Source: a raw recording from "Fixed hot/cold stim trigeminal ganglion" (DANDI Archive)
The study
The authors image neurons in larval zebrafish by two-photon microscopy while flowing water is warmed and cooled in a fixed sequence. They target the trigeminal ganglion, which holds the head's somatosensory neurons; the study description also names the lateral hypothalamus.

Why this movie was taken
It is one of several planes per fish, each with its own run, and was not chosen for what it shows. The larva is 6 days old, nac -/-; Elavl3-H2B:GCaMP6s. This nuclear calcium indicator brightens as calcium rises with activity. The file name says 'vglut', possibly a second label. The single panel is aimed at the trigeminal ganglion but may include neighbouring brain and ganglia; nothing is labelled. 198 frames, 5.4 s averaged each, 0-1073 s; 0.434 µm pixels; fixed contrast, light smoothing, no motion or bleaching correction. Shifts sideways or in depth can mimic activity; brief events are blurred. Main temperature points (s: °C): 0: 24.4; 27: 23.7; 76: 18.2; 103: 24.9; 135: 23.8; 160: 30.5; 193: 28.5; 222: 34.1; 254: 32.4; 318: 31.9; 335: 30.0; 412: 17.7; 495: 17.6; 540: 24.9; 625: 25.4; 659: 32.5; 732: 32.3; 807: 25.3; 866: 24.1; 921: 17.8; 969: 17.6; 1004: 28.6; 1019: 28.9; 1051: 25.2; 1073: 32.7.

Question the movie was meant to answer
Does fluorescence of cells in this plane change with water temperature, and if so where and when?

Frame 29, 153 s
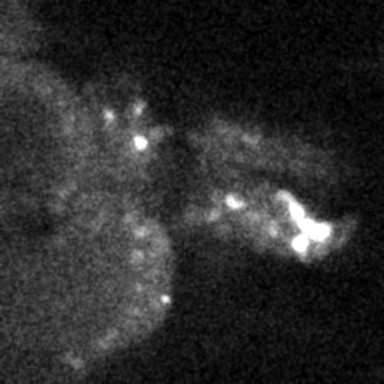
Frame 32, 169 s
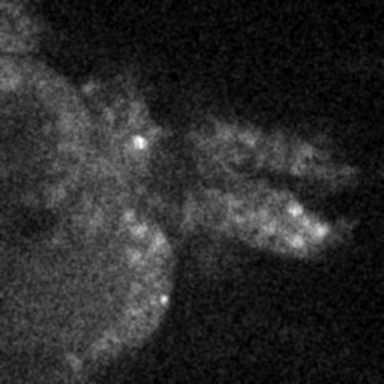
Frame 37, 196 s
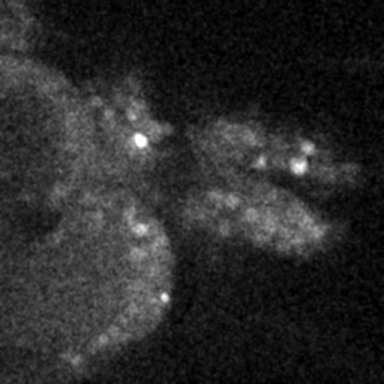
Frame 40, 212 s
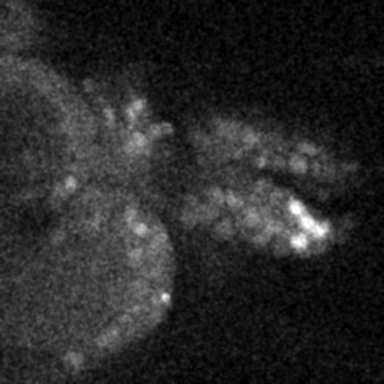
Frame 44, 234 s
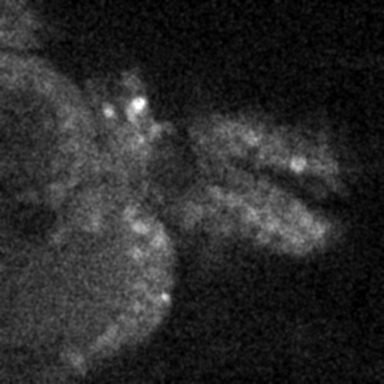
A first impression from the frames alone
Evenly spaced synchronous bursts, about 16 s apart, that shrink in size while spacing stays fixed during nearly constant heat. Frames and notes: the same distal nuclei fire at 223, 240, 256, 272 and 289 s, exactly three frames apart each time, becoming weaker until they vanish. Less regular bursts with similar spacing return in the next hot hold (692, 708, 719-724, 735, faint 757 s). Known: simple adaptation of a heat receptor predicts a smooth decline, not separated bursts. Inference: this could be an oscillation in heat-driven neurons, rhythmic escape attempts exciting touch or lateral line cells, or a small heater or flow ripple absent from the coarse temperature list. The constant spacing with falling size suggests that timing and gain are set separately. Spacing is only resolved to one 5.4 s frame.

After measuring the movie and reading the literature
Heat makes sensory ganglion cells flash together, irregularly
A group of sensory neurons beside the young zebrafish's brain flashes together again and again, mostly while the water is warm, but the even 16-second beat seen in one stretch of one recording does not return in other runs or other fish.

Could the data handling have made this? Each frame averages 13 raw frames (5.4 s), so bursts 13-19 s apart can all read as three frames. Averaging can therefore create the exact spacing, though not the bursts, which are confined to nuclei. The 42-54 excerpt also makes it look tidier: frames 40 and 58 belong to the train. One plane per run means cells above and below are unseen.

A small group of sensory neurons at the far end of a ganglion beside the larva's brain flashes together while the water is warm. This is seen in 5 of 6 recordings and 3 of 3 fish: 60 of 68 bursts fall in water of 28 degrees C or more, which fills about a third of the time. A deeper plane shows only small events. In the main movie each burst of the train falls to 19-30% of its height by the next frame, and little outside the cluster follows it.

The claim that timing stays fixed while size shrinks fails on replication. It holds in 1 of 10 hot holds. Other runs of the same fish give 7,5,3,4 and 7,3,2,4; fish 81 gives 4,4,4,9 and fish 45 gives 4,8,6. The main movie's second hold is 3,3,2,4 without steady decline.

Some results point the other way. The holds are somewhat more even than one random model (p=0.01; 0.03 without the main movie), although the result changes with the holds included and the minimum gap assumed (p=0.07, 0.18). Lag-3 periodicity is 0.17 to 0.37 in second holds, and fish 81's first hold has a lag-4 value of 0.54. Size tends to fall in 10 of 10 holds, but in only 6 of 8 once the first burst is dropped. A recovery time after each burst, or declining heat drive, could give this without a clock.

The cause is untested. Struggles exciting mechanosensory cells are my leading guess, not a result: small shifts of the lower brain coincide with bursts in pooled data (p<0.001), but plane 1 shows none and the upper brain region does not confirm it in hot windows. Heat-sensitive cells firing together, or jolts in the flow, remain possible. The ganglion's identity is also unlabelled.

The closest work opened, PMC10423815, reports unexplained spontaneous trigeminal transients without heat. What is left as new is warm-favoured group bursting in the recordings counted here. No source paper was found (a check is the record).

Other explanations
1. Heat-sensitive neurons that burst collectively, with movement as the result: about 30%. For: 60 of 68 bursts in warm water, strong onset bursts. Against: eight bursts outside warm water; synchrony needs coupling.
2. Random flow jerks, bubbles or other external jolts: about 10%. For: would move tissue and excite mechanosensors. Against: they should not favour warm water, unless heating disturbs the flow.
3. Intrinsic rhythm with recovery time, spacing set by run or fish: about 10%. For: mild excess evenness and lag-3 autocorrelation 0.74 in the main first hold, 0.36, 0.37, 0.27 and 0.17 in second holds. Against: lag-3 is 0.05, 0.04, -0.15 in other first holds; evenness depends on the assumed minimum gap.
4. Command-locked heater or pump ripple: about 4%. Against: burst times differ between runs; zero-lag cross-run correlations within fish 83 scatter from -0.42 to 0.46. A ripple with free phase is not tested.
5. Depth or sideways shift: about 2%. Against: discrete nuclei brighten while the adjacent lobe stays.
6. Central efferent drive: about 4%; untested.

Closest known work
Nearest opened: PMC10423815 (passages), GCaMP6s in cranial ganglia of 4-5 dpf zebrafish. Same: strong spontaneous trigeminal calcium transients of unclear source, with a pattern generator or efferent input suggested (text cites Figure 5B, not seen). Differs: touch, sound and water jets, no heat, no group bursts in the passages read. Left as new: a confined group bursting together mostly in warm water, in 5 of 6 recordings.
PMC6947483 (opened passages): lateral line efferents copy the motor signal and suppress hair-cell output in fictive swimming. Same: movement signals at a sense organ; differs: suppression, paralysed fish.
PMC5653240 (opened passages): Drosophila heat nociceptors fire burst-and-pause under noxious heat. Same: heat and bursts; differs: insect, laser heat, single-cell firing.
PMC12151342 (opened passages): temperature and swimming in larvae, bouts separated by 500-1800 ms; no ganglion imaging in the passages read.
PMC5868122 (abstract only): dopaminergic fibres to sense organs.

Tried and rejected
Fixed 16 s clock: rejected. Complete absence of regularity: not established. Decline special to one hold: not established, since a weak decline is general. Frame sharpness as movement measure: only plane 1 significant (p=0.01-0.02), not used. Motion by left-side registration: strong in main and fish 81, weak in hot windows of planes 1 and 2; by split regions: mixed. Brain cell at (182,70): lag-0 correlation 0.43 and 0.63, similar at other lags. Fish 45 without registration shows only four bursts; it drifts 35-39 px, so the registered trace was used, with no jump over 3 px.
CORRECTIONS after checking: the earlier zero-lag range was misread and lag-3 'near zero in the others' was true only of other first holds; both are fixed here.

